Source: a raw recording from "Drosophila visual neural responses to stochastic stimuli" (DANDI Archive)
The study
The authors altered ion channel expression in single neuron types of the fly motion-detection circuit, to ask how input timing sets speed tuning. Direction-selective T4 (light edges) and T5 (dark edges) compare neighbouring points in space; Mi4 is an inhibitory input to T4.

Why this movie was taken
It is one of many recordings collected to compare T4/T5 responses between manipulated and control flies; it was not chosen for what it shows. Living female Drosophila, optic lobe, two-photon imaging (930 nm), with RNAi against the calcium channel cacophony in Mi4. GCaMP6f in T4 and T5 brightens as calcium rises. Left: fluorescence, fixed contrast. Right: dF/F against each pixel's 25th percentile, black -100% to white +7961.7%. The clip covers 0 to 59.69 s, raw frames 1-780 of 12762, four averaged per frame (about 0.31 s; assumes 13 Hz, header says 3 Hz). Visual stimuli were used, but their content and times are not stored. No scale. Frames appear already motion-corrected; 523 raw frames shifted by over 8 px were moved back, leaving black margins and jumps. Pixels often lost to margins may have near-zero baselines and misleading dF/F. Stripes or uniform flicker are probably stray stimulus light.

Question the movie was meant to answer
Does T4/T5 calcium fluorescence change during the session, where and when, and can this be separated from image movement?

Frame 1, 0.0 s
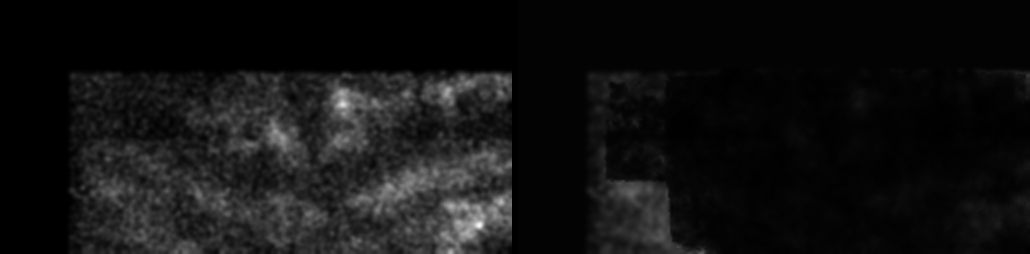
The tissue is the optic lobe of a living fly, where T4 and T5 neurons turn changing light into direction signals. From other work, T4 dendrites lie in the inner medulla and T5 dendrites in the outermost lobula layer. Both send axons to four lobula plate layers, sorted by preferred direction. Each cell compares inputs from neighbouring points that arrive with different delays, and excitation that outlasts inhibition raises its calcium. Mi4 supplies T4 with slow, GABAergic inhibition. Cacophony is the presynaptic calcium channel that triggers transmitter release, so knocking it down in Mi4 should weaken or retime that inhibition. T5 does not rely on Mi4 as a direct input and offers a useful comparison.

At the start, T4/T5 processes fill curved bands of neuropil separated by dimmer gaps, with a few brighter patches that may be clustered terminals or dendrites. The bands are probably lobula plate or dendritic layers, but this view cannot assign them. One frame also cannot tell high calcium from dense GCaMP6f expression. Most of the tissue shows little dF/F on this very wide scale, so no strong response stands out; the raised block beside the margin has straight edges and probably reflects unreliable baselines, not active neurons.

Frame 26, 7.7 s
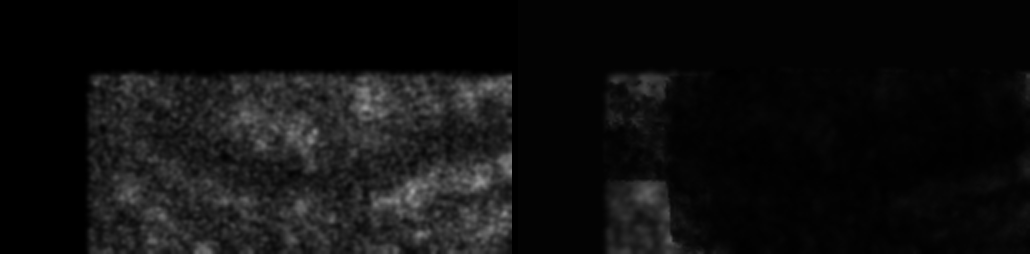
T4/T5 processes give a strong, brief calcium response as the clip opens, then settle to rest. At 0.3 s the central and third upper clusters, a strand of arbors along the uppermost neuropil and the patch below the slanting band flare together, with focal dF/F over the same arbors; each stands about three times as far above the dark gap between bands as it does later. The upper clusters and strand lose most of this by 1.2 s, as expected when calcium is cleared and GCaMP6f unbinds. The patch fades more slowly, over about 3 to 4 s, so its calcium probably fell gradually, although a focal shift could contribute.

The tissue slides sideways during the first second, but the flare remains once arbors are compared at matched places, and the slanting band keeps its level, so movement or excitation light alone explains it poorly. Diffuse background falls over the first 2 s too, including in the gaps. Stray stimulus light may therefore be dimming, which would suit T5, but that is a guess. From about 4 to 7.7 s every group keeps a steady, low level over the gap; this is the resting state against which later rises can be judged.

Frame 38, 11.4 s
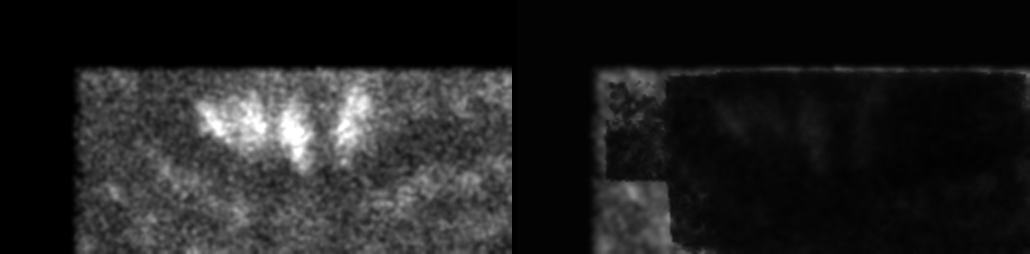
T4/T5 calcium rises in separate groups of processes just as the diffuse background lightens. The background roughly doubles between about 9 and 11 s in gaps and arbors alike, as stray light from a brightening stimulus would do. A Mi4-driver control fly lightens within half a second of the same time and responds then too, so a shared stimulus probably drives this. A brightening scene should favour T4.

The central upper cluster begins first, faintly by 9.2 s. A slanting process in the lower neuropil, at the corner nearest the side margin, follows at 9.8 s, peaks at 10.2 to 10.5 s and has faded by 11.4 s. The central cluster and its neighbour nearer the margin rise steeply at 10.2 s and peak by 10.8 s. A third cluster, farther from that margin, climbs from 10.5 s and is bright at 11.4 s, while the other two have begun to dim.

This staggered order suits an edge crossing the retinotopic columns, though cells with different preferred directions could also produce it. The clusters intensify where dim processes already lay, and the slanting band gains nothing beyond the background, so movement or stray light alone cannot explain them. Their dF/F looks weak only because the scale is so wide. Any role for weakened Mi4 inhibition cannot be judged here.

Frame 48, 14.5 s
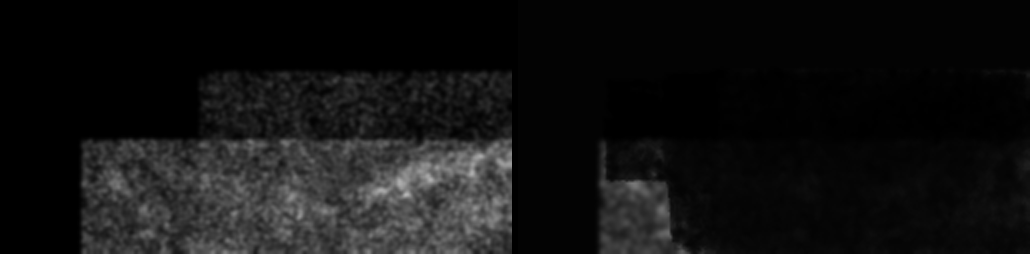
The T4/T5 response ends in the order it began: the two clusters nearer the side margin are close to rest by 12.0 s, while the third peaks then as a sharp, curved arbor around a dim core. That cluster weakens by 12.3 s but stays above rest at 12.9 s, reaching it only near 13.5 s. Each group therefore has its own brief calcium rise, which strengthens the idea of an edge sweeping across neighbouring columns, although separately timed inputs still fit.

The drop within one to one and a half seconds suits calcium clearance and GCaMP6f unbinding once excitation ends. The background stays raised after the clusters have fallen, so the arbors follow a transient drive while the stray light, if that is what it is, marks a scene that remains bright. The tissue moves little from 11.4 to 12.9 s and the slanting band persists, so movement alone explains the decay poorly. At 14.5 s the upper neuropil falls in a margin sampled by only some averaged frames; its darkness is not inhibition. The slanting band looks slightly brighter, but so does surrounding tissue, so a response there is uncertain.

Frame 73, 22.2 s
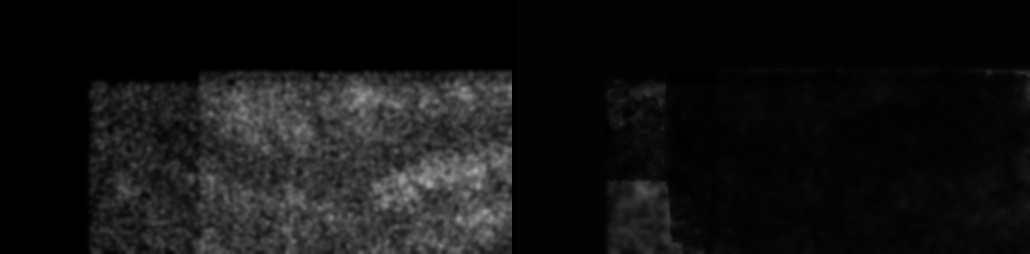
T4/T5 processes stay near their resting calcium level through this interval, with no repeat of the staggered response seen around 11 s. The three upper clusters remain dim, diffuse patches, standing as far above the gap as they did at rest before the response. The slanting band persists throughout, softening at 15.7 s, sharpening by 19.7 s and broadening again by 20.9 s without a sustained dF/F rise. This suits small focal shifts and mixed alignments across densely labelled arbors better than calcium entry, and makes a response in that band at 14.5 s less likely. Below it, the patch bright at the start of the clip looks slightly brighter at 20.9 s, but no more than it varies between other frames.

The neuropil beside the side margin leaves the sampled area at 19.7 and 20.9 s and is only partly averaged in at 22.2 s, so its dimness is not inhibition. The raised dF/F block vanishes and returns weaker with it, confirming that it follows sampling.

The background holds its raised level until about 21 s and begins to fall by 22.2 s. If it is stray stimulus light, the scene was steadily bright while the arbors were quiet, as expected of cells that answer moving edges rather than constant light.

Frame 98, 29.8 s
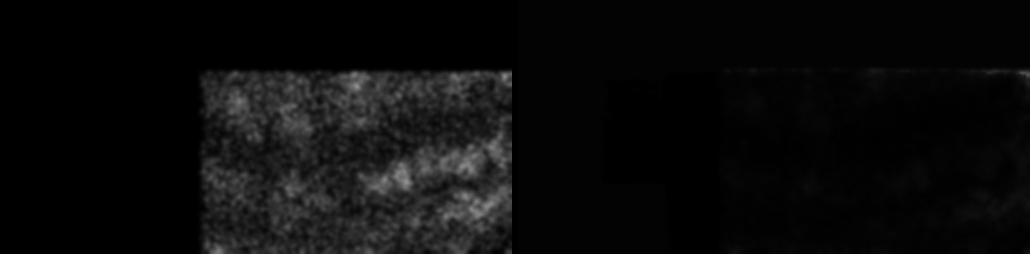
T4/T5 processes give a second kind of response, this time while the background darkens. The diffuse background falls by about half between 21 and 27 s, as stray light from a dimming stimulus would do; control and other knockdown flies darken at much the same time. Dimming should favour T5, which signals dark edges.

The upper cluster nearest the side margin rises weakly from 22.8 to 23.4 s. The central cluster, the third cluster and clumps in the slanting band then brighten together at 24.9 to 25.2 s, with faint focal dF/F: the middle clump reaches more than twice its usual height over the gap, and the central cluster about twice. The margins barely move during this rise, so an alignment jump does not explain it, although the tissue shifts slightly just before and refocusing could contribute.

By 25.8 s a new margin cuts through the upper neuropil, hiding most of these clusters; when they return at 27.1 s they are at rest. The slanting band loses its extra signal between 25.5 and 27 s, and the patch below it stays raised over much the same period. The slanting band, silent during the brightening near 11 s, thus responds here, so these arbors probably prefer dark edges or another direction.

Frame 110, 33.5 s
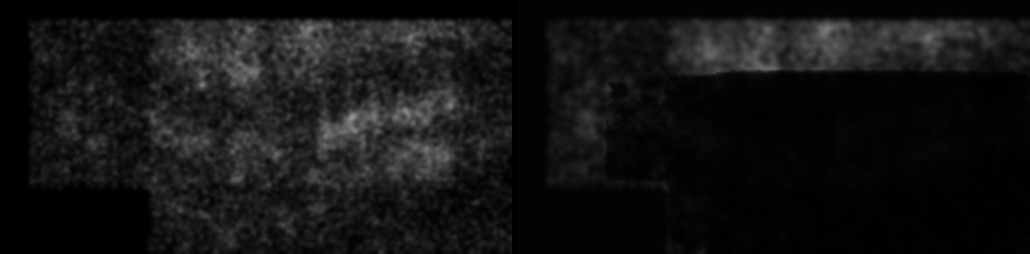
T4/T5 processes show no clear calcium response here; the same resting, densely labelled arbors reappear in shifted positions. Between 30.5 and 31.1 s the slanting band, the patch below it and the upper clusters jump together, by about as much as the image margins. Arbors that keep their place relative to the frame edge suggest that alignment imposed most of this jump, not movement of the brain.

The upper neuropil's dF/F rises in one straight-edged strip as it is sampled again, then stays raised through 33.5 s. Near-zero baselines explain this better than simultaneous activation. Its fluorescence shows only diffuse clusters flickering slightly, without the ordered rise and decay seen near 11 s.

The band softens at 30.5 and 31.7 s and regains contrast by 32.3 s, probably through focus or averaging. Its abrupt vertical ends at 33.5 s suggest mixed alignments, not silenced arbors.

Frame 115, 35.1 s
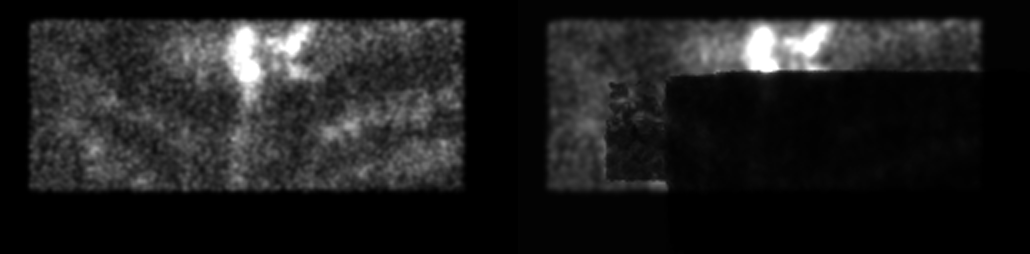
T4/T5 processes again produce a strong calcium response, comparable to the one near 11 s, and again as the background lightens. One upper cluster brightens faintly at 34.5 s, gains a bright core at 34.8 s and reaches the top of the contrast scale at 35.1 s. A forked arbor farther from the side margin joins strongly only in that last step, while the neighbour nearer the margin is still near rest. The central cluster led near 11 s too, but its margin-side neighbour then joined before the farther one, so the order is not the same. An edge reaching neighbouring columns in turn, or separate inputs, could produce it. The steepening rise probably reflects growing calcium entry, exaggerated by GCaMP6f's cooperative calcium binding.

The background starts up at 34.2 s and has doubled by 35.1 s, so a brightening scene is the likely drive and T4 the likelier source. The first cluster tapers into a faint strand toward the lower neuropil, perhaps a neurite or bundle sharing the calcium rise. The arbors drift together by several pixels from 34.5 to 35.1 s, but the cluster more than doubles its height over the gap at its realigned place while the slanting band gains nothing, so neither movement nor stray light explains this focal rise. Near-zero baselines inflate its dF/F.

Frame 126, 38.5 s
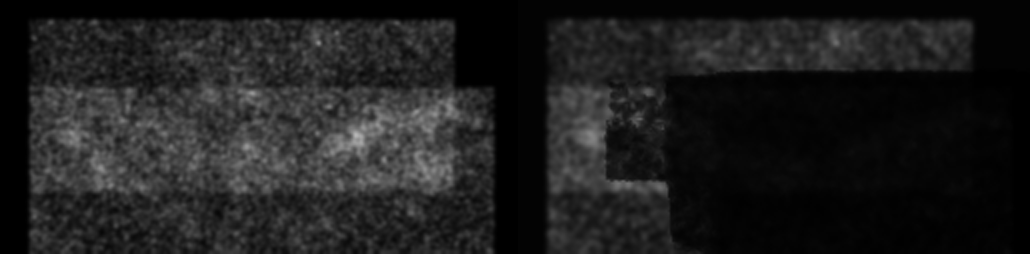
T4/T5 calcium activity now spreads toward the side margin, then ends. By 35.7 s the forked arbor has dimmed, while the central cluster stays bright and the upper processes nearer the margin join it. These peak around 36.3 s with a bright spot at their outer edge, as the central cluster fades. A separate slanting process in the neuropil below, also toward the margin, flares briefly then and is gone by 36.9 s.

The upper clusters have activated in both directions from the centre, so the single outward-moving edge I favoured at 35.1 s no longer fits well. An edge reversing, several stochastic stimuli, or cells with different preferred directions could each produce this order.

Each cluster fades over roughly a second, and nearly all are at baseline by 37.8 s, as expected when calcium is cleared and GCaMP6f unbinds. The larger slanting band persists throughout, which argues against movement alone. At 38.5 s mixed alignments darken the upper neuropil; that is not inhibition.

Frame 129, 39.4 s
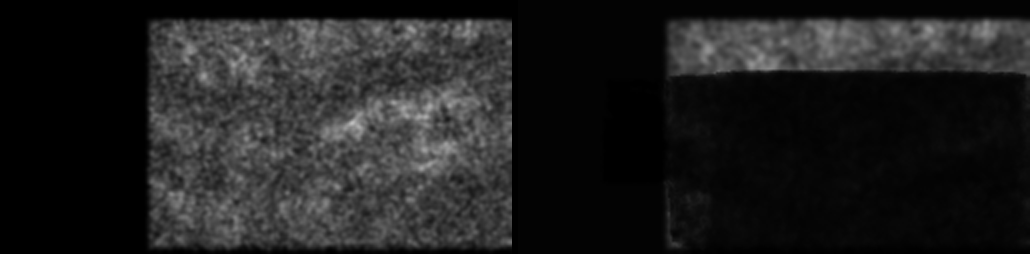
T4/T5 processes probably return to rest after the strong response, with no renewed sweep. Once the upper neuropil is fully sampled again at 39.4 s, its clusters are diffuse and dim, without the bright cores of 35 to 36 s, as expected if calcium has been cleared. Their raised dF/F fills the whole upper strip and ends at a straight edge, so near-zero baselines explain it better than joint activation.

The slanting band blurs at 38.8 s, then sharpens at 39.1 s together with the patch below it, and both persist at 39.4 s. Recovery within one step suits refocusing or cleaner averaging of the same dense arbors better than a calcium rise. The band stays nearly in place while the margins jump, so alignment here largely holds the tissue steady.

A small spot in the lower neuropil appears only at 39.1 s with faint dF/F; it could be a brief local calcium rise or a passing focal shift. The neuropil near the side margin is unsampled at 39.4 s, not silent.

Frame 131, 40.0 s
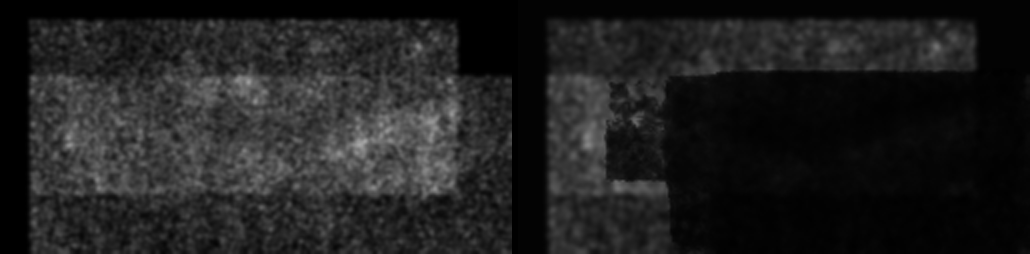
T4/T5 processes show no clear ordered response here, though two small spots in the uppermost neuropil may carry a brief calcium rise. Both stand out more at 39.7 s, with focal dF/F, and remain faintly visible at 40.0 s although fewer averaged frames sample that strip by then. Brightening of just these arbors could reflect local excitation, but the band sharpens in the same step, so a small focal shift is equally likely. The upper cluster that stands out at 40.0 s lies over a diffuse patch already present at 39.7 s, and one frame cannot establish a new rise.

The neuropil beside the side margin brightens in two straight-edged steps as more averaged frames cover it. A spot there at 40.0 s has a faint counterpart at 39.7 s, so it is probably a resting arbor coming back into view. Its high dF/F follows near-zero baselines. The slanting band persists but blurs at 40.0 s, as mixed alignments would produce without any fall in calcium.

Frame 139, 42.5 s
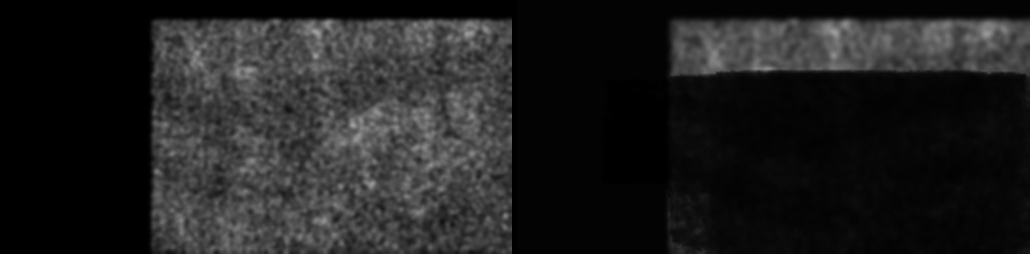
T4/T5 processes probably stay near resting calcium, with no ordered response like those near 11 and 35 s. The slanting band and a parallel, fainter band below it stay distinct from 40.3 to 42.2 s and mostly hold their places while the margins jump, apart from a brief slip at 41.2 s, so they are probably densely labelled arbors correctly realigned in most frames.

At 41.5 s the arbor beside the side margin stands out, with a faint arc of processes running from it through the lower neuropil. Spots occupied much the same places at 40.3 s, and the arc is only partly visible at 42.2 s, so a focal shift is at least as likely as a brief calcium rise. The side neuropil's darkness at 40.9, 41.2 and 42.5 s is lost sampling, not inhibition.

At 42.5 s the bands lose contrast within one step while gaps around them lighten, suiting defocus or stray light better than calcium clearance. Thin processes stand out in the uppermost neuropil, with focal dF/F streaks; one frame cannot separate a new response from focus and unreliable baselines.

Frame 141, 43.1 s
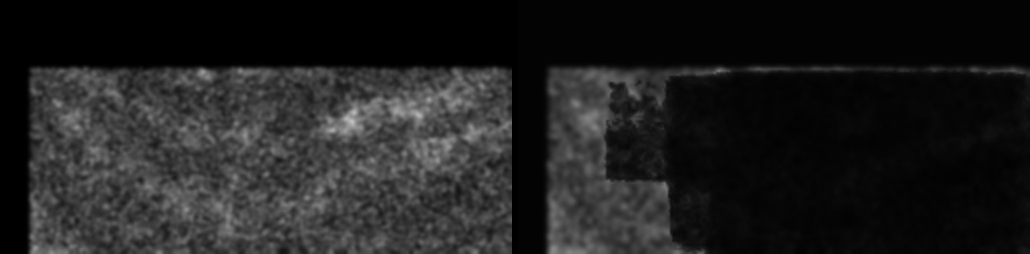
T4/T5 processes probably remain near resting calcium, with the same dense arbors coming back into register. By 43.1 s the slanting band regains its bright inner clump and the parallel band below it reappears, both close to their 42.5 s positions, while the gaps around them darken. That pairing fits recovered focus or cleaner averaging after the mixed alignments at 42.8 s better than calcium entry, although a small rise in the clump cannot be excluded.

The faint arc running from the side neuropil through the lower neuropil is visible again at 43.1 s. Its return together with the sharper bands strengthens the view that it is resting, labelled arbor, and weakens the brief calcium response considered at 41.5 s. The side neuropil brightens in straight-edged steps as it is sampled again, so its high dF/F is not activation.

The thin uppermost processes are only partly sampled at 42.8 s and then lost, so whether they carried a response stays unresolved.

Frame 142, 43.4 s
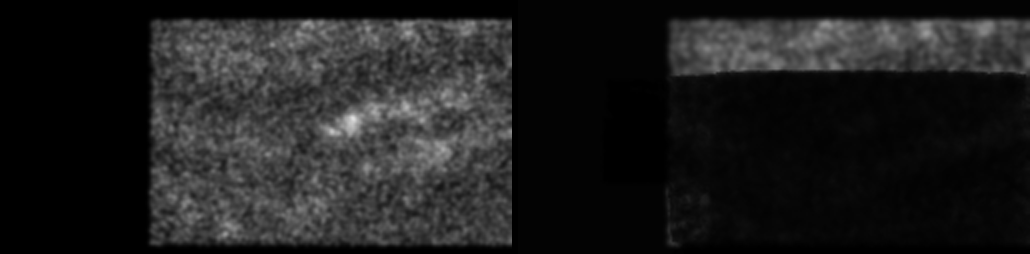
T4/T5 processes probably remain near resting calcium, and the dense arbors come further into register. The inner clump of the slanting band and a clump in the parallel band below it both stand out more than at 43.1 s, in nearly the same places, while the gap between them looks darker. Sharpening of both bands together, without a focal dF/F rise, suits better focus or more consistent alignment. A small calcium rise in the inner clump remains possible, because the wide dF/F scale could hide it.

The uppermost neuropil is sampled again and shows only diffuse, weak patches, without the bright cores of 35 to 36 s. Its dF/F is raised along the whole strip up to a straight edge, as near-zero baselines would produce. Any response in the thin processes seen at 42.5 s has therefore either ended or was a focus effect. The side neuropil has left the sampled area, so its darkness is not inhibition.

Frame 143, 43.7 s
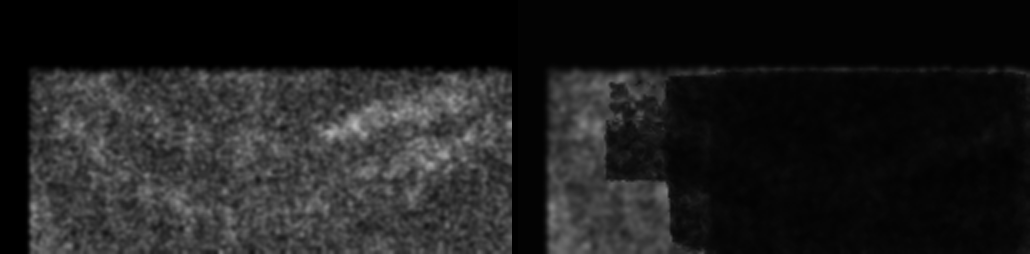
T4/T5 processes show no clear calcium response over this step; dense arbors stay in register while different parts of the neuropil come into view. The slanting band and the parallel band below it hold their places although the margins jump, as correctly realigned tissue would. The inner clump dims while the rest of its band stays as distinct or slightly more so. A small calcium rise at 43.4 s that is now decaying is possible, but such a redistribution within one step fits a slight focal shift or noise at least as well, and dF/F shows no focal change there.

The side neuropil, unsampled at 43.4 s, returns with diffuse patches and the faint arc running into the lower neuropil. That arc's repeated reappearance further supports resting, labelled arbor. The high dF/F there fills straight-edged blocks rather than following the arc, so near-zero baselines explain it better than activation. The uppermost neuropil is now unsampled, so its activity is unknown.

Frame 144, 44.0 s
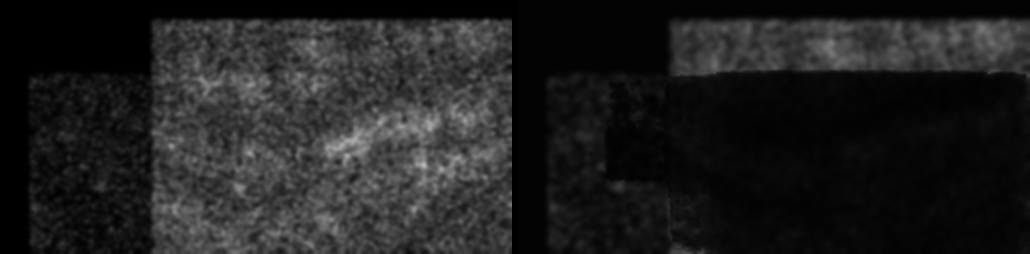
T4/T5 processes probably remain near resting calcium, with one patch in the upper neuropil worth watching. As that strip is sampled again, a diffuse cluster near its middle stands slightly above its surroundings in both fluorescence and dF/F. It lacks the bright cores of 35 to 36 s, and dF/F is raised along the whole strip. A resting arbor over near-zero baselines is therefore likelier than a response, though an early calcium rise cannot be excluded from one frame.

The slanting band's inner clump stands out again after dimming at 43.7 s, but the whole band now lies slightly lower in the tissue view, without focal dF/F. Imperfect realignment or a small focal shift explains this better than calcium entry, and makes the clump's 43.4 s prominence less likely to have been a response.

The side neuropil darkens uniformly up to a straight edge because fewer averaged frames sample it; neither inhibition nor calcium clearance need be involved.

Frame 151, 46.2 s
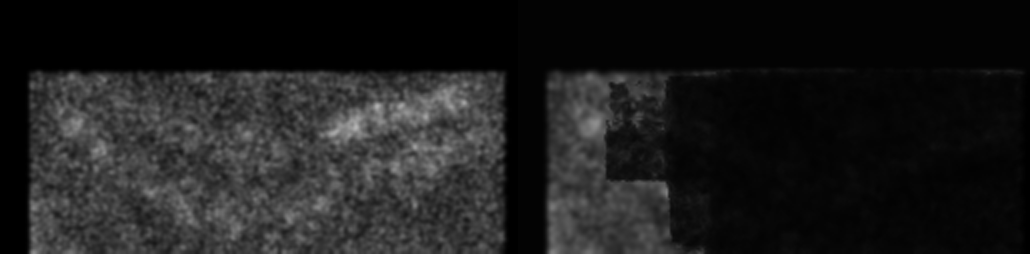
T4/T5 processes probably stay near rest throughout, in the main bands and in the smaller groups alike. The upper patch flagged at 44.0 s did not build into a response: it is indistinct at 44.9 s. Several patches along that strip stand out at 45.5 s in fluorescence and dF/F and mostly soften by 45.8 s, but they rise no higher above the gap than the same arbors do at rest, and they lack the bright cores and ordered spread of 35 to 36 s. A sharper focal plane and noise over near-zero baselines explain them well enough.

Beside the side margin, two neighbouring spots are clear at 46.2 s, the outer one with focal dF/F. Faint counterparts lie in nearly the same places at 44.6 s, when fewer averaged frames sampled them, and the outer spot is no brighter at 46.2 s than it has been in earlier quiet frames. These are therefore labelled arbors coming back into view, not a calcium rise.

The slanting band persists; a clump near its outer end stands out only at 44.6 s, without focal dF/F, which does not establish a response. The background remains at its raised plateau, so the arbors are quiet under what is probably a steadily bright scene.

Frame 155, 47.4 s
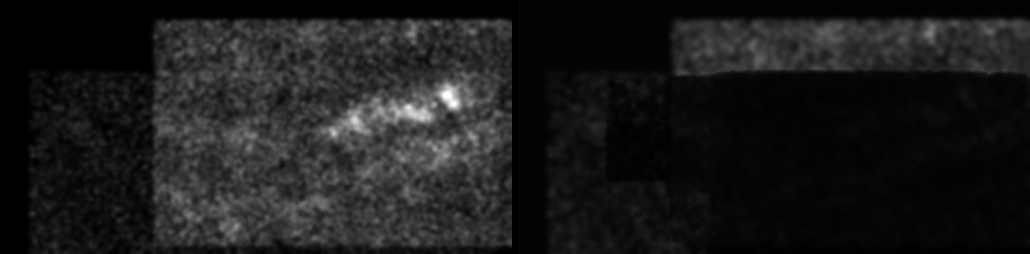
T4/T5 processes in the slanting band undergo a calcium rise as the background begins to darken, recalling the band's response at 25 s. Its outer clump emerges at 46.5 s, strengthens at 46.8 s and is very bright by 47.1 s, when middle and inner clumps join; by 47.4 s the outer clump stands about twice its usual height over the gap. A build-up over about a second, favouring particular arbors, suits calcium entry into neighbouring columns at different strengths. Small tissue shifts continue, but the outer clump keeps growing at its realigned place and the margins barely move until 47.1 s, so alignment does not explain it.

The gap below the band darkens together with tissue elsewhere, by about a fifth, as stray light from a dimming stimulus would fade. That weakens refocusing as the explanation, and a dimming scene would favour T5, the dark-edge cell. Faint dF/F along the band is weak support, since this scale would hide even a doubling.

Beside the side margin, the two spots blur into a diffuse strand by 46.8 to 47.1 s, probably through focus; that neuropil is then undersampled, not inhibited. A small uppermost spot at 47.4 s has focal dF/F over unreliable baselines.

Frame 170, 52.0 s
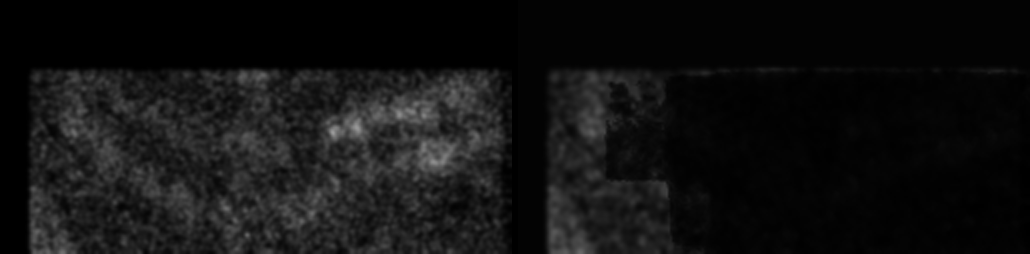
T4/T5 calcium in the slanting band peaks and then decays while the background goes on falling, which makes this a convincing response to probable dimming. The inner clump overtakes the outer one by 47.7 to 48.0 s, and both stand out at 48.9 s. Neighbouring arbors thus peak at different times, though mixed alignments alter their balance in single frames such as 48.3 s. The clumps lose their bright cores by 49.8 s, while the parallel band stays visible through 50.5 s.

The upper clusters give a second, weaker and overlapping response. The one nearest the side margin rises from 48.0 s and the central and third follow, brightest at 48.9 s with focal dF/F over the same arbors, at roughly one and a half to two times their usual height over the gap. They hold this at 49.2 s, and when that neuropil is fully sampled again at 50.8 s they are back near rest. The same dimming may drive both groups, perhaps in different layers or cell subtypes.

By 52.0 s the slanting band is dim, consistent with calcium clearance, although the parallel band has also softened and less stray light reaches the tissue. The side neuropil's spot and arc return as resting arbors.

